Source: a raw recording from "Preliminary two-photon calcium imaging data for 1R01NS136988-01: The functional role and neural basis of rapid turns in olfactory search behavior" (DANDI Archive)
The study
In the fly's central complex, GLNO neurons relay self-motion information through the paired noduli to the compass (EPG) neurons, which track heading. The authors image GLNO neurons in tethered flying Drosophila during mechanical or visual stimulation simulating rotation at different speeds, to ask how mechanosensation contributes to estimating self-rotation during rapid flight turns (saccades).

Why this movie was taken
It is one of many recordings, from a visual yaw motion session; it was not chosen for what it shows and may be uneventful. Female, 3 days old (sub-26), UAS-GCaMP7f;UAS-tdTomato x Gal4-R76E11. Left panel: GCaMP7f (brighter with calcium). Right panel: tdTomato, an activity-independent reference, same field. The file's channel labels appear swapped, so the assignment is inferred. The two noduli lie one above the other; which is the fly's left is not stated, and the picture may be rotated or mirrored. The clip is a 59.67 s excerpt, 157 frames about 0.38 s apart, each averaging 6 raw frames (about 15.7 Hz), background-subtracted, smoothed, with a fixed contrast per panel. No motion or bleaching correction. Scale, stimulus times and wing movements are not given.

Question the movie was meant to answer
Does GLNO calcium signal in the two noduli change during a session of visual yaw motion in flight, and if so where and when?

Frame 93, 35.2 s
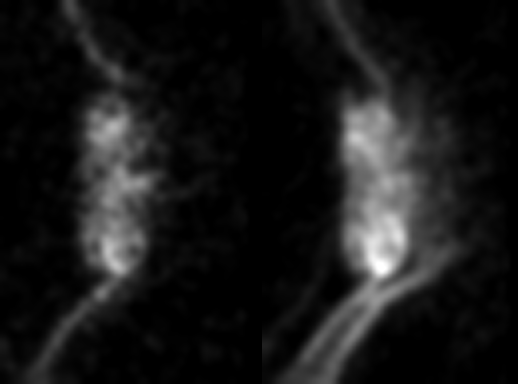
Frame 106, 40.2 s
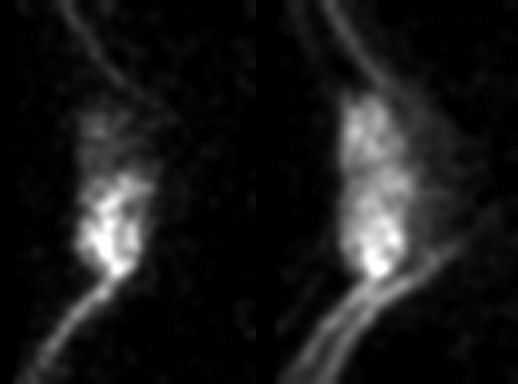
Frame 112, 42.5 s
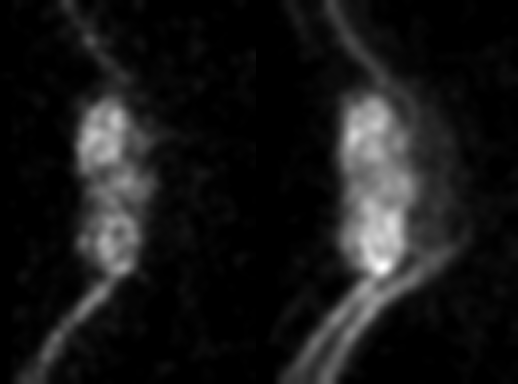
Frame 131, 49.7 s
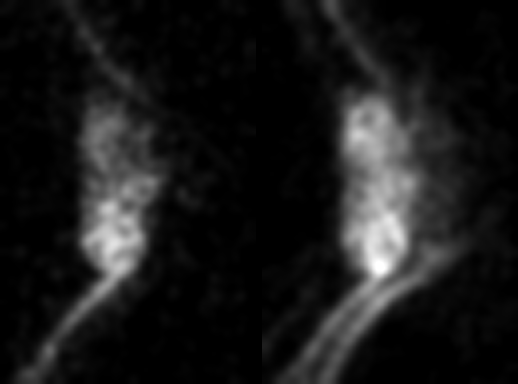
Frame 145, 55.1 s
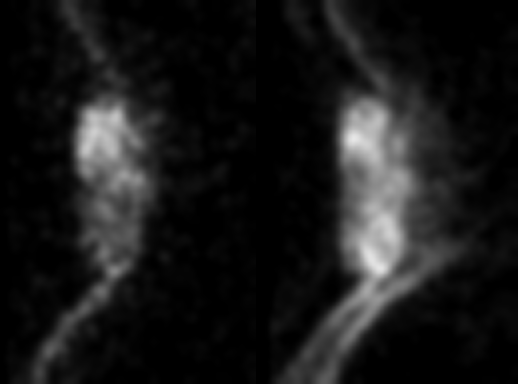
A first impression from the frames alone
A lower-side bout is cut short in one cycle, and the upper side leads about two seconds early. Seen: at the matching point of other cycles the lower nodulus leads for about a second or more (18.7-19.5, 30.2-31.7 and 55.8-56.2 s). Here its lead is brief at 43.2 s, and by 44.0 s the upper terminals are ahead; they stay ahead to 47.4 s. The same cycle phase therefore gives the opposite sign. Inference: a fixed visual stimulus alone would not do this, so the fly's steering, its flight state or a gating input may have overridden the visual drive here. This frame range may help separate visual from motor signals.

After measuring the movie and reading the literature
One cycle skips its lower-side activity bout
In one flying fruit fly, two paired brain regions that receive turning signals light up in alternation in a pattern that repeats every 12.6 seconds, and in one of five cycles an expected short burst on one side was missing while its partner stayed active; departures as large occur elsewhere in this fly and in all four other visually stimulated flies, and the cause cannot be told from these movies.

What cannot be tested comes first: the movies carry neither the stimulus log nor the wingbeat record, so the cause of this event is open.

GLNO neurons give input to PEN neurons in the noduli, which update the fly's compass (connectome). In this flying fly the noduli work as a seesaw (r = -0.88) whose pattern returns about every 12.6 s.

The event is real. In 4 of 5 cycles the lower nodulus leads for 1.1-1.9 s before the deep upper bout; in the cycle at 43-45 s it leads for one frame. At 44.0 s the lower is at 0.69 of its mean and the upper at 1.24. The neurite tracts, alternative ROIs and half-ROIs agree, and red signal and total GCaMP are normal. The first reader's wording needs one change: a shallow upper lead came early, while the deep bout came at roughly its usual time.

Could processing have made it? Each frame averages six raw frames, 0.38 s, so the missing bout spans several frames and is not an averaging effect, although brief saccade-length events would be blurred. One imaging plane, smoothing and no motion correction remain, but tracts and red channel argue against them. The excerpt matters more: it holds only five cycles of a much longer session, so how rare a skip is cannot be known.

Is it special? Five visual flies share a waveform aligned to the start of recording (mean r = 0.52, p = 0.0007, robust to dropping any fly, absent at 11.5 s), which suggests a scheduled stimulus, though sub-21 aligns poorly and the period was picked from these data. Departures of similar size occur in 5 of 5 visual flies, and in this fly three other episodes are larger. A similar upper-ward cycle at this phase is seen in 2 of 4 other visual flies, 1 of 5 cycles each.

Evidence against the ordinary reading: in this fly the other four cycles agree closely at this phase (0.00 to 0.14 against -0.20), so the event stands out locally (t = -6.9, uncorrected, four cycles). My earlier claim that this phase is loosely locked held in only 2 of 5 flies and failed here. A changed stimulus is also possible: sub-31 dips at the same session time, but residuals are not significantly correlated between flies.

The nearest opened paper images P-EN neurons in the noduli of walking flies (PMC5440168); flight turns are known to alter HS-cell motion responses (PMC9523382). What is left as new is one described skip in GLNO during flight. Steering, adaptation, intrinsic fluctuation and stimulus change all remain. Comparing every cycle of the full session with the archive's wingstroke trace would decide.

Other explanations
(a) Steering, saccade or gating input overrode the visual drive (about 30%, a subset of the variability above). For: both noduli change in opposite directions, total GCaMP unchanged, and an otherwise tight phase in this fly is broken. Against: no wing data; departures as large are common.
(b) The stimulus differed in this cycle (about 20%). For: at the same session time (59-60.5 s) sub-31 also falls 0.5-0.7 below its cycle mean, and main vs sub-27 residuals lean together (r = 0.26, p = 0.07). Against: main vs sub-31 r = 0.14 (p = 0.26), main vs sub-21 r = -0.08; the mechanosensory fly, with another stimulus, dips then too. The test has only 22-48 s of overlap per pair, so it is weak.
(c) Flight stop (below 5%): summed GCaMP normal, but flight was not recorded in the file.
(d) Motion, focus, bleed-through or display (below 3%): against it are tracts, half-ROIs and the red channel.
(e) No stimulus entrainment, free alternation (below 10%): against it is the cross-fly alignment. In its favour: the block-shuffle test also passed in the mechanosensory fly (p = 0.018), and phase-randomised surrogates do not reach significance in sub-21 (p = 0.16).

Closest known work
Nearest opened: PMC5440168 (passages). P-EN neurons imaged in the left and right noduli of walking flies; activity follows rotational velocity. Same: paired noduli as a left-right turning readout. Differs: P-EN not GLNO, walking not flight, no repeated yaw cycle. Left as new: only the description of one skipped GLNO bout in a flying fly.
PMC9523382 (passages): in tethered flight, saccade-linked efference copy suppresses motion responses in a subset of HS cells. Same general kind; other neuron.
PMC9477501 (passages): connectome, GLNO inputs to PEN neurons.
PMC10522332 (passages): walking flies reverse optomotor turning over seconds. Behaviour only.
PMC10705278 (passages): LNOa airflow tuning.
PMC10175609 (abstract only): optic flow in the locust compass network.
From memory, unchecked: a preprint by Hulse and colleagues (2023) on visuomotor competition in rotational velocity estimates, which may already state the proposed mechanism.

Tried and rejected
Rejected as explanations: motion, focus, bleed-through, duplicate frames, ROI choice. Withdrawn on re-check: 'loosely locked phase' as a general rule (2 of 5 flies). Inconclusive: session-time residuals as a test for a changed stimulus. Not specific: block shuffle of the 12.6 s fold. Half-ROI noise (SD 0.009) is a lower bound, because smoothing is shared. Checks returned nothing as the search limit was reached, so novelty is only partly checked.

